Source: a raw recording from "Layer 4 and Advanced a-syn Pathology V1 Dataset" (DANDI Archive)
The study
Alpha-synuclein preformed fibrils, which seed Lewy-like aggregates, were injected into mouse primary visual cortex (V1), and neuronal calcium was imaged there in living mice, in layer 4 at 3-6 months and in another line at an advanced stage.

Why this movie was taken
It is one of many runs collected to follow V1 activity after injection. Scnn1a-Cre:GCaMP8s mouse 1087 was imaged by two-photon 5 months after injection; the file does not say whether it received fibrils or was a control. The run is labelled DG, read as drifting gratings; stimulus times are not stored. GCaMP8s, mainly in layer 4 excitatory neurons, brightens when they fire and does not label aggregates. Left: fluorescence, fixed contrast. Right: same field, dF/F above each pixel's 30th percentile in this clip, black 0% to white +51%; fine speckle is noise, embossed edges are tissue motion. Excerpt of raw frames 701-1300 of 1500 (10 Hz), 4 averaged per frame: 150 frames, 0.4 s apart, 0-59.6 s of clip time. Frames were rigidly aligned, downsized and smoothed; bleaching was not corrected. Scale not recorded; orientation may be rotated or mirrored. Not chosen for its content; may be uneventful.

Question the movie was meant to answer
Does calcium signal change in these V1 neurons during the visual stimulation run, and if so where, when and how synchronously?

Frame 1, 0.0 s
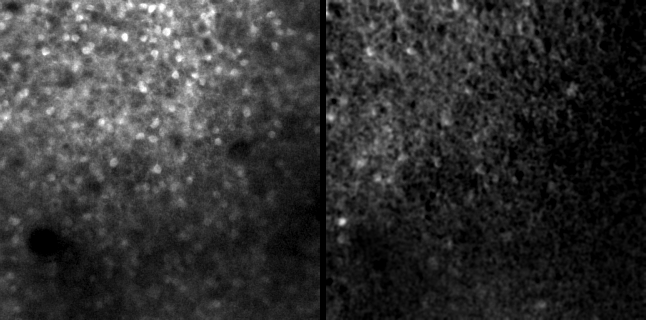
The tissue is living mouse primary visual cortex, where excitatory layer 4 neurons receive visual input from the thalamus, excite one another locally and pass activity on to other layers. Each spike opens voltage-gated calcium channels, and GCaMP8s binds the incoming calcium and brightens, so a firing cell body flares quickly and fades as calcium is cleared. Drifting gratings should recruit neurons tuned to each orientation and direction; because mouse V1 intermixes preferences, responders are expected to be scattered rather than grouped in columns. The run tests whether such recruitment occurs five months after injection, but it cannot by itself reveal aggregates or a fibril effect.

Many small labelled somata sit in a glowing neuropil of dendrites and axons, densest on one side of the field and fading toward the other, probably through uneven expression, depth or optical access. Two dark, cell-free gaps are probably blood vessels. At this moment the network is in sparse, low-level activity: a handful of separated somata stand above their own baselines, most clearly one near the larger vessel, while the neuropil in the well-labelled region is only slightly raised. Most bright somata show little dF/F, so their brightness mainly reflects indicator content or resting calcium. There is no field-wide synchronous event, and a single frame cannot link this activity to a grating.

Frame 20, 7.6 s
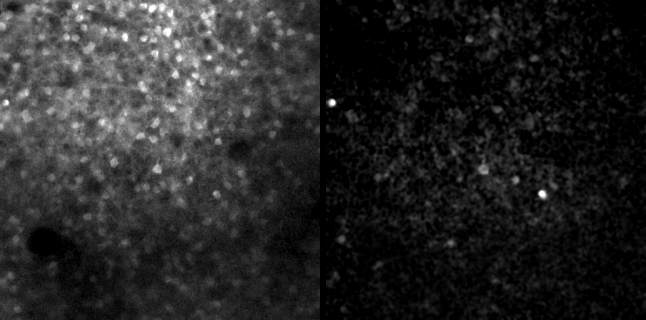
Activity passes between different small sets of layer 4 neurons rather than recruiting the whole population. The soma that flared beside the larger vessel has dimmed by 1.2 s, when cells at the field's margin and one just beyond the well-labelled region are active instead. Two widely separated somata then fire together, one at that margin and one near the smaller vessel: both rise at 6.8 s, peak at 7.2 s about 65% above their surroundings, and are slightly lower at 7.6 s. A rise and turn this fast fits brief spike bursts, and the shared timing suggests common input, though one coincidence proves nothing. The cell near the vessel was barely visible before, so its brightness reflects calcium rather than indicator content.

The neuropil swings across the whole field within one or two frames, peaking near 2.0, 5.6 and 6.8-7.2 s. Embossed cell edges at 5.2 s show slight tissue movement, but at 2.0 s the tissue has hardly shifted. Shared activity in dendrites and axons, or a change in collected light, could each produce such swings. Without stimulus times, none of this can be called visually evoked.

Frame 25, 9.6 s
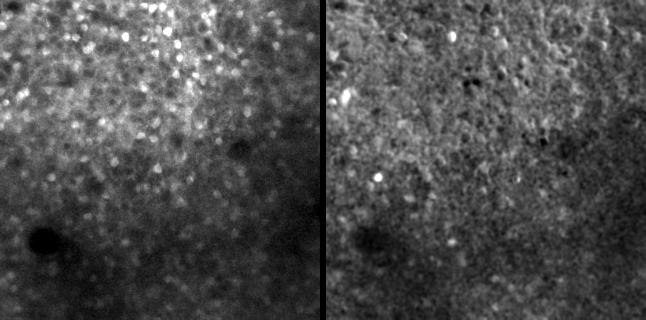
A new, widely separated set of layer 4 neurons takes over, and its members become active within less than a second of one another. The soma near the smaller vessel fades over about 0.8 s as calcium is cleared. By 8.4 s a cell between the well-labelled region and the larger vessel has flared, along with one out in the dim tissue. By 8.8 s another deep in the well-labelled region and a small cluster at its margin are also strong, while the neuropil is near baseline, so this is selective recruitment. Shared tuning or common input could explain it. The first cell remains raised through 9.6 s, suggesting repeated spiking rather than one brief burst.

At 9.6 s fluorescence jumps by about 15% of baseline in every part of the field. Labelled somata brighten with the neuropil and their outlines stay sharp, which argues against loss of focus; a sideways shift of under a pixel explains the embossed edges but not a rise everywhere. In layer 2/3 of mouse V1, neuropil fluctuates coherently over at least 200 µm [PMC5519560], so shared activity is plausible, but a change in excitation or collected light would look alike.

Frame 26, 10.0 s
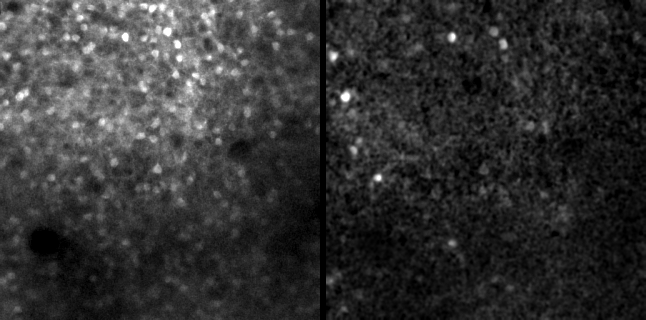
The sparse ensemble stays active while the field-wide signal ends. The neuropil falls from about 22% to 9% above baseline within one 0.4 s frame, and the embossed cell edges vanish as the tissue shifts back sideways by a fraction of a pixel. The movement accounts for the embossing, but too little changed in the image for it to explain the shared brightness. A brief coherent neuropil response, perhaps arousal-linked, or a change in collected light remains possible.

The cell between the well-labelled region and the larger vessel, the one deep in that region and the strongest cell at its margin remain bright through the change, so their elevation is not a motion artefact. The first has now been raised for about 1.6 s, which fits repeated spiking better than a single spike, while the margin cell has strengthened since 9.6 s. A pair of neighbours deep in the well-labelled region and a cell at the field's margin also stand out now; the preceding swing obscured their onsets, so their synchrony with the others is uncertain. Most somata stay quiet, so recruitment remains selective.

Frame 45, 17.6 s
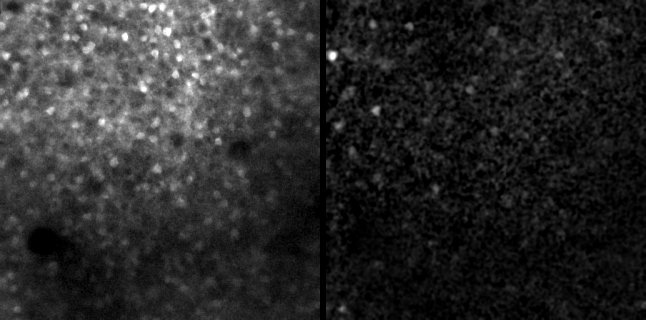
The separated pair that fired near 7.2 s fires together again, while the ensemble active at 10.0 s breaks up cell by cell. The margin member of the pair flares at 10.4 s and becomes the brightest cell at 10.8-11.2 s; its partner near the smaller vessel rises in the same frame but fades by about 11 s. A repeated joint onset strengthens the case for shared input, although the decays differ.

The older ensemble's strongest margin cell is nearly gone by 12.4 s. The cell deep in the well-labelled region dips near 13.6 s and briefly recovers at 14.0 s. The soma between that region and the larger vessel dims at 11.2 s, brightens again at 12.4-14.0 s, then fades by 16.4 s, which fits renewed spiking. Another cell at the field's margin is quiet at 11.2 s, active from 12.0 s, weaker at 15.2 s and the strongest responder now. A soma inside the well-labelled region appears at 12.0 s, peaks near 13.2 s, dips and recovers. Recurring visual drive could produce such repeats, but spontaneous or arousal-linked firing would look alike.

The background falls by 11.2 s and is raised through 12.0-14.0 s with slight tissue movement, so it is not clear evidence of synchronous firing.

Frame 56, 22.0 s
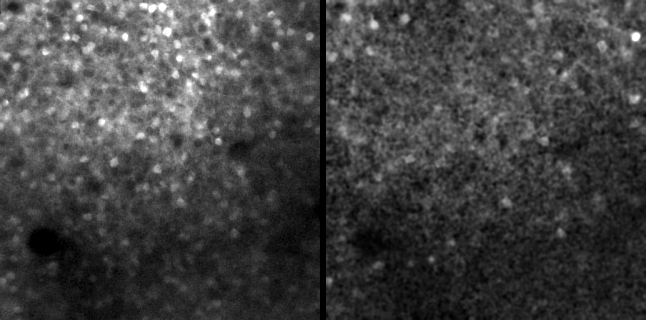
A new small ensemble fires nearly together, and a different part of the field then takes over. The margin cell stays strong through 19.2 s but weakens by 20.0 s, when a close neighbour and several other somata in that part of the well-labelled region flare in a single 0.4 s step, having not stood out at 19.6 s. Their shared onset suggests common input. Several stay above baseline at 20.4 s while the field around them dims, so this is real firing. Most fade by 22.0 s as calcium is cleared, while a cell at the opposite margin appears by 21.2 s and becomes the strongest.

At 20.0 s the neuropil is raised around the active cells but not in the dim tissue, and at 20.4 s the whole field drops about 10% below baseline with its cells still in place. It is raised by 21.2 s and, with some fluctuation, at 22.0 s, when movement is minimal. Shared neuropil activity, visual or arousal-driven, is plausible; a change in excitation or collected light is the main alternative, since labelled somata swing with the neuropil. The dimming should not be read as silencing.

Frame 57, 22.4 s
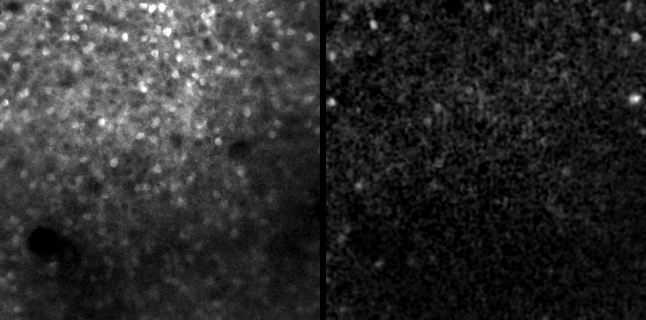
The neuropil loses its raised signal across the field within 0.4 s, leaving a few neurons clearly active. Labelled somata dim with it: nearly all fall by several percent in the same frame, while their outlines stay in place. Tissue displacement is therefore an unlikely cause. A brief shared neuropil response ending quickly is possible because GCaMP8s is fast, and so is a change in excitation or collected light; the shared fall in neuropil and quiet somata does not separate them.

The selective firing does not follow this collapse. The strongest margin cell at 22.0 s dims, while its neighbour along the same margin brightens sharply and becomes the strongest responder. At the opposite margin another soma flares, and one at the edge of the well-labelled region becomes clear. Rising against a falling background, these cells are probably spiking. Their overlapping onset across the field could reflect shared visual or arousal-related input, or coincidence; stimulus times would be needed to tell.

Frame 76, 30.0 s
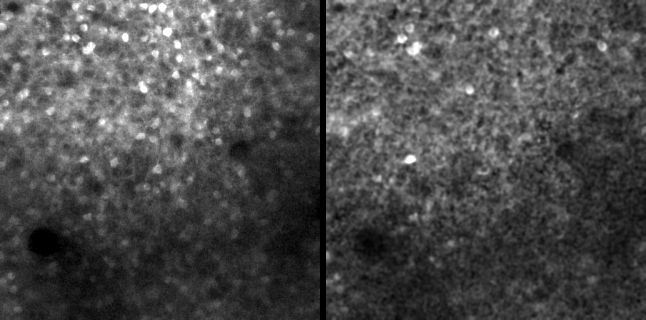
Local groups of layer 4 neurons fire and fall quiet, and one soma clearly fires again. At 24.8 s movement embosses the tissue, but two close neighbours beyond the edge of the well-labelled region are genuinely raised. By 26.4 s a nearby soma and an adjoining pair inside that region are strong while the neuropil stays low. The soma weakens by 27.6 s, while the pair's brighter partner switches, so its two cells are related but not in step. Cells on opposite margins of the field are also strong together at 26.8-27.2 s. All are near baseline by 28.8 s.

At 30.0 s the same soma flares again, with a tight cluster in the well-labelled region standing out; one of the pair is only slightly above its raised surroundings. Repeated visual or local excitatory input could reactivate these cells, although two episodes cannot show stimulus locking.

The neuropil jumps within 0.4 s, to about 21% above baseline. Every labelled soma checked brightens with it and stays in place, so displacement is unlikely. Coherent neuropil activity is plausible, but a change in excitation or collected light would look alike.

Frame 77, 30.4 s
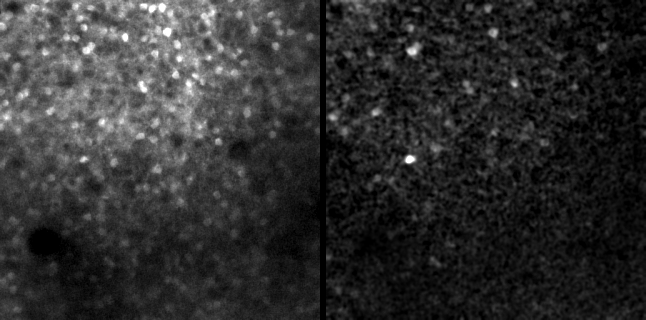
The broad neuropil elevation disappears within 0.4 s, leaving a few layer 4 neurons still active. Quiet labelled somata dim by about 9% in the same frame without changing position, so this is not tissue moving back into place. A short, summed neuropil response or a change in collected light fits better, and the fall in all compartments leaves both open.

The soma at the edge of the well-labelled region stays strongly raised as its surroundings darken, which supports real spiking with calcium still elevated. In the tight cluster only the brightest cell stays strong; its touching partner is dimmer and the nearby member almost vanishes, so close neighbours do not share one time course. The recurring pair remains only weakly raised.

Another soma deeper in the well-labelled region now rises against the falling background, probably beginning to fire. Recruitment remains sparse and only loosely coordinated, with no evident link to a grating.

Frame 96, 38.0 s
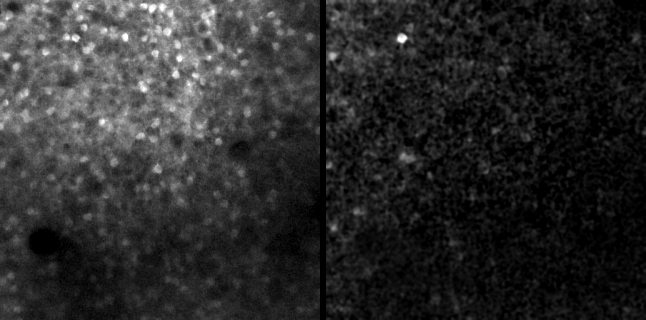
Activity in the layer 4 network spreads through several cells in succession. The soma at the well-labelled region's edge falls near baseline by 31.6 s as calcium clears, then rises again at 33.2-34.0 s, probably with renewed spiking. A soma beside the larger vessel jumps from baseline to about 50% within 0.4 s at 32.0 s and stays raised to about 36 s. Several margin neurons join by 32.8 s, and another cell within the well-labelled region dominates at 33.6 s. Their overlap suggests shared input. One margin cell remains detectable through 38.0 s, fitting repeated firing. At 36.0-37.2 s a different soma, close to the edge cell, fires strongly and decays, with a brief second response inside the well-labelled region at 36.4 s.

Nearly the whole field drops below baseline at 35.2-35.6 s, is above it by 36.0 s, and dips again by 36.8 s. Fluorescence of quiet somata and neuropil changes together, so this is not selective silencing; its cause is unresolved.

At 38.0 s a soma deep in the well-labelled region dominates, having risen over about 0.8 s. Its flare far exceeds the background, supporting new spiking, though its trigger remains unknown.

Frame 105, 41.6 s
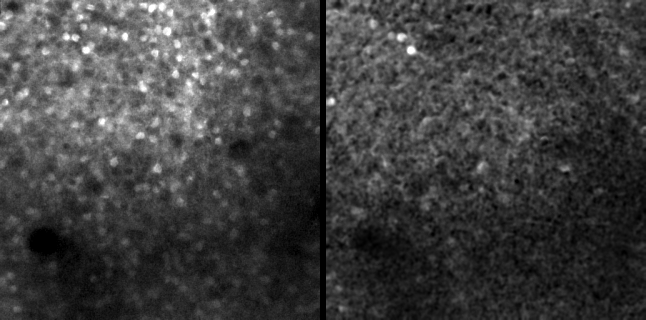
Repeated spiking in one layer 4 neuron is joined by activity in its immediate neighbours. The soma deep in the well-labelled region that dominated at 38.0 s sinks into the background by 39.2 s, then flares again by 40.0 s, fitting calcium clearance between separate bursts. It stays detectable through the field-wide dimming at 40.8 s, when a touching neighbour is also faintly raised. By 41.6 s another close neighbour, first faintly visible at 41.2 s, becomes one of the brightest responders, with a sharp rise in raw fluorescence too. Their overlapping but staggered activity could reflect shared input or local excitation. A cell at the field's margin also reappears, while one beside the smaller vessel weakens after 39.2 s.

The neuropil swings repeatedly, dropping at 38.4 s, rising at 39.2 and 40.0 s, falling about 10% below baseline at 40.8 s and returning to about 15% above it by 41.6 s. Embossing at 40.0 s shows slight movement, but at 40.8 s the tissue lies almost exactly in its usual position. Movement alone therefore does not explain the swings; shared neuropil activity and changes in collected light both remain possible.

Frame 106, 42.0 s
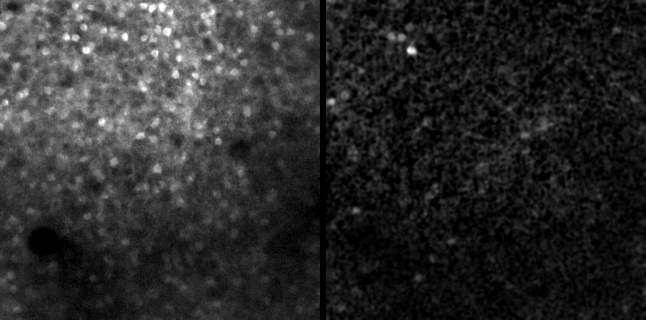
The local group deep in the well-labelled region diverges, as one of its layer 4 neurons keeps gaining calcium. The strongest of the three neighbouring somata rises further relative to its darkening surroundings, from about 32% to 40%, so it is probably still spiking. The middle soma drops sharply to about the level of the third, which barely changes. Shared input may have brought these cells together, but it did not hold them to one time course. The margin cell remains detectable, and a compact soma near the larger vessel now stands clear of the background, only modestly raised.

The neuropil loses its elevation across the field within 0.4 s. The tissue shifts by only a small fraction of a pixel, so focal movement is a poor explanation. The end of a short neuropil response or a change in excitation or collected light would fit better. Part of the middle soma's apparent drop reflects this shared fall, but it also falls relative to its surroundings.

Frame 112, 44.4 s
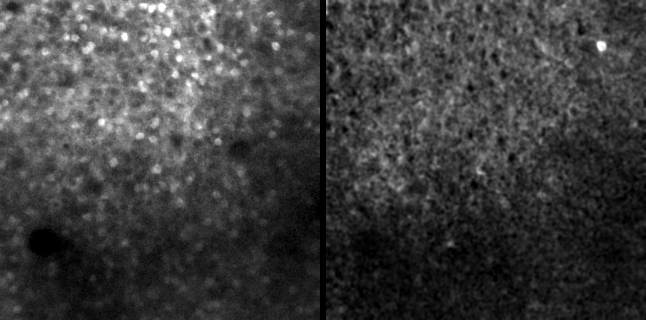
One layer 4 neuron near the field's margin fires strongly after a spell with few clear somatic signals. Absent from dF/F at 44.0 s, it dominates at 44.4 s and is also bright in raw fluorescence, so its calcium probably rose within about 0.4 s through a brief spike burst. The dominant soma of the earlier trio, which was still gaining at 42.0 s, had fallen close to its neighbours by 42.4 s, a drop consistent with rapid calcium clearance once its burst ended.

From 43.2 to 44.0 s almost the whole field lies about 5% below baseline, including the neuropil. The tissue shifted at 42.8 s but is close to its usual position through most of this spell, so displacement does not explain the dimming; weak firing could still be hidden by it. The neuropil then rebounds within one frame, and nearly every labelled soma brightens too. A slight sideways shift accompanies the rebound and adds texture. Summed dendritic and axonal activity is plausible, but a change in collected light could look the same; no link to a grating can be shown.

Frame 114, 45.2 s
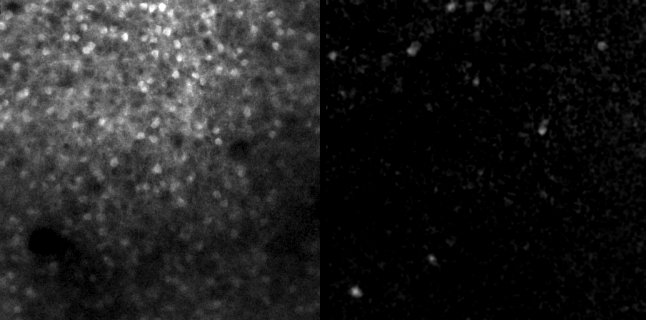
A new scattered set of layer 4 neurons takes over as the margin cell's burst ends. That cell fades over about 0.8 s, consistent with calcium clearance after brief firing, though the falling background exaggerates the drop. By 44.8 s two touching somata inside the well-labelled region and one beside the smaller vessel are raised, and both sites persist at 45.2 s. Two further somata, well separated in the dim tissue around the larger vessel, are both faint at 44.8 s and brighten together at 45.2 s. They rise against a darkening field with the tissue in its usual position, so they are probably spiking. Their joint onset suggests common input to these two, while the earlier rise of the other cells argues against one synchronous volley across the whole set.

The neuropil rebound weakens by 44.8 s, and the field is at or below baseline by 45.2 s. The tissue shows no displacement at that point, so an unstable focus is a poor explanation. A short neuropil response or a change in collected light remains possible.

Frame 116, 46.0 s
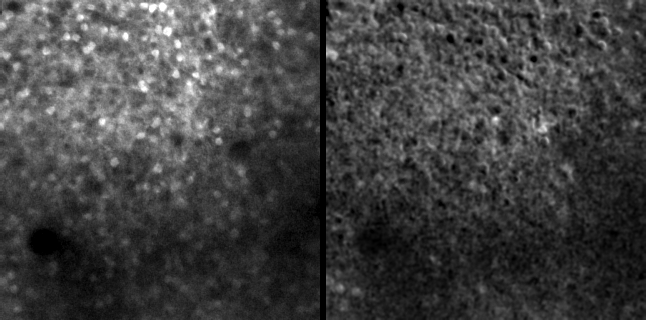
The brain shifts sideways slightly in this interval, perhaps because the animal moves, while a field-wide fluorescence swing partly hides individual layer 4 neurons. At 45.6 s nearly the whole field sinks below baseline with the tissue still in place. The touching pair inside the well-labelled region and the two somata around the larger vessel fade, fitting calcium clearance exaggerated by the falling background, while the cell beside the smaller vessel almost disappears.

By 46.0 s the field jumps to about 16% above baseline within one frame. Embossed edges mark a sideways shift of under a pixel, yet every labelled soma checked brightens, by about 18% on average, so the cells have not left the imaging plane. The small shift can make light and dark edges but not so general a rise. A brief summed neuropil response, perhaps arousal-linked, could contribute; a change in excitation or collected light cannot be excluded.

The site beside the smaller vessel brightens again, and a compact spot appears nearby within the well-labelled region. Both exceed the background and could be spiking, but shifting edges make these two less certain.

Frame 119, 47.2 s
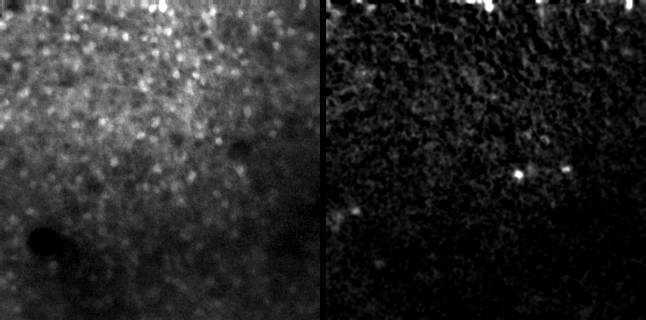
A small, scattered set of layer 4 neurons begins firing, and its strongest members stay active through the next displacement. A soma just beyond the well-labelled region, on the side of the smaller vessel, appears by 46.4 s and rises steadily to about 60% above its surroundings at 47.2 s as the background falls, so repeated spiking is likely. A cell bordering that vessel follows, faint at first and clear by 47.2 s. Another beside the larger vessel rises by 46.4 s, peaks near 46.8 s and is already fading. A round soma deep in the well-labelled region, near the field's edge, is also strong from 46.4 s. Common input could recruit them, but their different time courses argue against one volley.

The compact spot inside the well-labelled region is gone by 46.4 s, so movement may have exaggerated it. The neuropil falls in steps from well above baseline to only slightly above it. At 47.2 s embossed cell edges and a poorer image match show real displacement, which makes small somatic changes unreliable. Bright patches stretched along the field's very edge are alignment artefacts, not firing cells.

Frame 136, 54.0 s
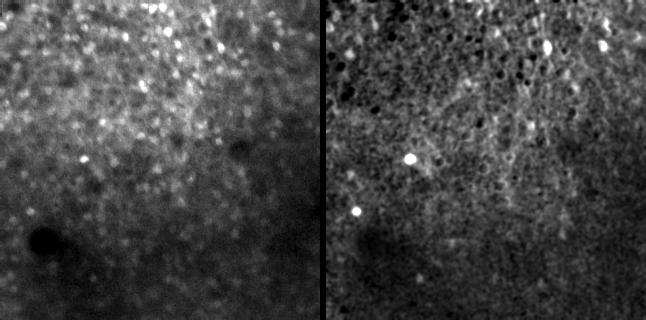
Two layer 4 neurons on the larger vessel's side of the field fire repeatedly while most other activity is brief. The soma beside that vessel stays detectable throughout, bursts to about 130% above its surroundings at 50.0 s, decays over the next 2 s and flares again at 54.0 s. The soma between the vessel and the well-labelled region is raised at 49.6-50.0 s, is lost by 51.6 s, then climbs from about 53 s and is already strong before its partner's second burst. Their activity overlaps twice, but this lag of nearly a second argues for loosely shared input rather than locked firing. The cell strong at 47.2 s fades slowly through 49.2 s, one bordering the smaller vessel fires at 49.6-50.0 s, and the round soma near the field's edge stays raised until about 49.6 s.

The neuropil, near or slightly below baseline through 49.2 s, is raised by 53.6 s and more so at 54.0 s. Dark, cell-sized spots and an unusually poor image match at 54.0 s do indicate displacement. One of two bright somata toward the margin had been raised since 53.2 s and is probably firing; the other appears only now and may be partly shifted into view.

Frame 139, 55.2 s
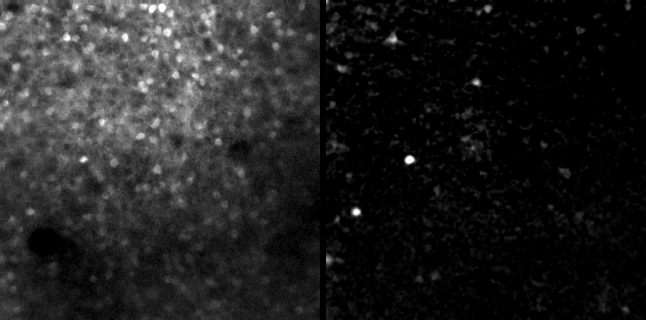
Two layer 4 neurons, one beside the larger vessel and one between it and the well-labelled region, hold high calcium together while the signal around them collapses. Both peak at about 90-100% above their surroundings at 54.4-54.8 s. By 55.2 s the vessel-side cell is clearly declining while the other stays near its peak. This is one continuing episode, best explained by a sustained burst followed by calcium clearance at different rates; dF/F is clipped in these cells, so the decline is clearer in raw fluorescence. Shared input is possible but not shown.

The two bright somata toward the margin fade over about 0.8 s as the dark, cell-sized spots also weaken. Calcium clearance would look like this, but displacement had probably inflated at least one of them at 54.0 s. A soma near the smaller vessel is gone by 54.8 s. Two others, inside the well-labelled region, emerge then and strengthen at 55.2 s against the falling background, so they are probably beginning to fire.

The neuropil declines by 54.8 s, then drops about 13% to below baseline within 0.4 s. Cells keep firing through it, so this is not silencing; its cause is uncertain while the tissue is shifting.

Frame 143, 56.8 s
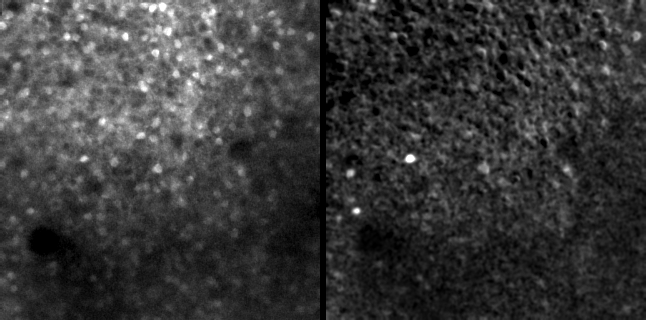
One layer 4 neuron inside the well-labelled region fires a brief burst while the two long-active cells on the larger vessel's side clear calcium. Of the two somata that emerged there at 54.8 s, one flares by 55.6 s, in raw fluorescence too, holds at 56.0 s and falls by 56.4 s. The other peaks at 55.2 s and is nearly gone by 56.4 s, a second brief transient with an earlier peak. The cell between the vessel and that region dims from about 90% to 55% above its surroundings between 55.2 and 56.4 s, and its partner from about 75% to 45%, both expected of a falling calcium load.

A few somata near the larger vessel and one near the smaller vessel rise around 55.6 s and outlast the background's fall at 56.0 s, so shared input is possible.

At 56.8 s the neuropil jumps from below baseline within 0.4 s. Dark, cell-sized spots and embossed edges show that the tissue has shifted, but nearly all labelled somata brighten, so displacement does not account for the whole rise. Relative to their surroundings those somata mostly do not rebound. A brief neuropil response cannot be excluded.

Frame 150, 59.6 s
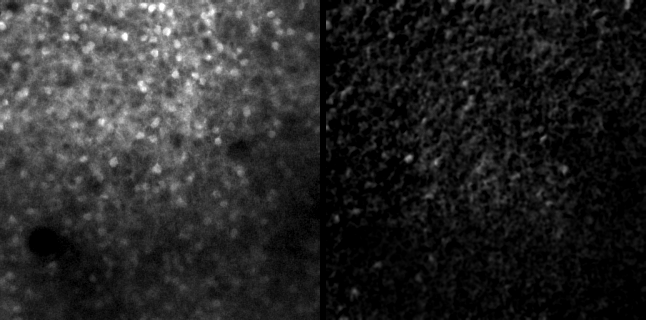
Two layer 4 neurons in the dim tissue around the larger vessel fire together, and they are the same separated pair that brightened together at 45.2 s. Neither stands out at 56.8 s, yet both flare by 57.2 s while the neuropil falls, peak at 57.6 s and decline through 58.4 s, a rapid rise and slower fall expected of calcium entry and clearance. They keep their signal while the tissue shifts back and forth, so displacement does not explain it. A second joint onset, with such similar decay, makes common input or a direct connection more likely than coincidence.

Of the two long-active cells, the one between the vessel and the well-labelled region rises again at 57.2 s as the background drops, probably through renewed firing, and its partner changes little. Both then fade, the vessel-side cell to near baseline and the other to a faint trace, consistent with calcium clearance.

The neuropil dips at 58.4 s and briefly rebounds at 58.8 s. A cell at the field's corner brightens to 59.2 s, and one soma inside the well-labelled region outlasts the rebound, then both fade. The clip closes on sparse firing, with visual drive neither shown nor excluded.

